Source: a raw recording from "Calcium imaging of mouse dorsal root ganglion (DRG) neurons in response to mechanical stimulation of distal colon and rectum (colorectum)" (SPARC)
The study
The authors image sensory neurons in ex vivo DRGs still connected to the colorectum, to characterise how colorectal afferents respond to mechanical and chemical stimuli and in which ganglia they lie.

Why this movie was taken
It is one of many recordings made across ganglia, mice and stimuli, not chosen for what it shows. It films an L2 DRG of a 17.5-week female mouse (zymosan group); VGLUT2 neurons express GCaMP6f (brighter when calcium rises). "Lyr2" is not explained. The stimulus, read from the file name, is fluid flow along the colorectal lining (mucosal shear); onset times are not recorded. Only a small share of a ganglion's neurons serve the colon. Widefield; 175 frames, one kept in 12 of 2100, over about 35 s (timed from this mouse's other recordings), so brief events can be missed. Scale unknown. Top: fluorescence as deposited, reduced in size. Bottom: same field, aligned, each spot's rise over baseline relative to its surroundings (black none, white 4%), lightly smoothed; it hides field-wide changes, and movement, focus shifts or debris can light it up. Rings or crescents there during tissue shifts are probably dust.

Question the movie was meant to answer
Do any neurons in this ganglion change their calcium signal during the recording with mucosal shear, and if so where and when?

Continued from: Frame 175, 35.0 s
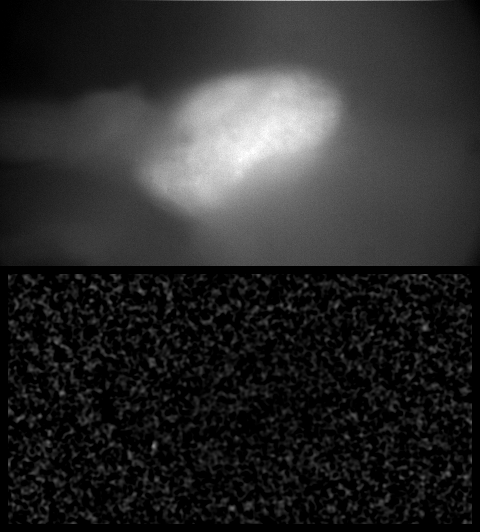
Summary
VGLUT2 sensory neurons in this L2 ganglion report firing through GCaMP6f: spikes reaching the soma open voltage-gated calcium channels, and brightness falls as pumps, exchangers and stores remove the calcium. Most somata showed no isolated rise; four fixed places did. A first neuron rose from 0.4 s, peaked at 0.8 s, fired again at 1.8 s and gave a small rise at 18.3–18.5 s. The second, three to four soma widths away, was raised from 0.8 s with peaks near 1.8–2.8, 3.8, 5.6 and 7.0 s. It was weaker at 12.7–12.9 and 16.7 s, and strong again at 18.9–19.7, 20.7–21.7 and 23.1–24.9 s. A third, trunk-side neuron gave short transients near 4.4, 6.0, 8.2, 9.9, 11.3, 12.2, 12.9, 22.3 and 23.9 s and its largest burst at 28.4 s. A small neighbour pressed against the second peaked at 24.7 s, stayed weakly raised until 26.8 s and probably rose again near 29 s. The whole preparation shifted by about a tenth of a soma's width or less from about 7.8 s to 29.8 s.

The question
Yes for a change, no for its cause. Three neurons very probably changed their calcium signal, and a fourth, small neighbour probably did. All lie in the trunk-side half or the brightest middle of the ganglion; the second marks the brightest part and the trunk-side cell lies about five soma widths from it. The tiny source at the trunk-end margin built up slowly and is probably a fixed speck. Onset times are missing, but the other four shear recordings examined also show a displacement lasting roughly 22 s, so 7.8–29.8 s may be the flow period; that is a guess. If so, the first, second and trunk-side neurons were all firing before flow, so the movie gives no evidence that shear started their activity. The same three places also light up in a distension recording of this ganglion, and the second neuron in another shear recording of it.

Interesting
1. The second and trunk-side neurons fired before the displacement began. They also fired within the first 5 s of the distension recording, before the ganglion shifted there. Mucosal afferents are generally silent at rest (PMC6288476), so these may be another class, cells made excitable by zymosan, or neurons not serving the colon. I am confident of the early firing, not of its meaning. Time-stamped flow, no-flow controls, nerve block and untreated mice would test this.

2. The two main cells mostly fired apart. The second was nearly silent at 8.5–10.5 s while the trunk-side cell kept firing; the reverse held at 18.7–21.9 s. Separate receptive fields, different thresholds or independent spontaneous firing could explain this. The mismatch is fairly certain. Local probing of the colon and retrograde tracing could map each ending, and repeated flow pulses would test for shared drive.

3. The small neighbour rose as the second neuron passed its peak and outlasted it (25.3–26.8 s). A similar source appears in the same place in the other shear recording. This could be its own low-rate firing, slow clearance, or coupling between touching somata, possibly through satellite glia. I am fairly sure it is a separate source, less sure it is a neuron. Confocal imaging at full frame rate with paired recording, then gap-junction block, would test it.

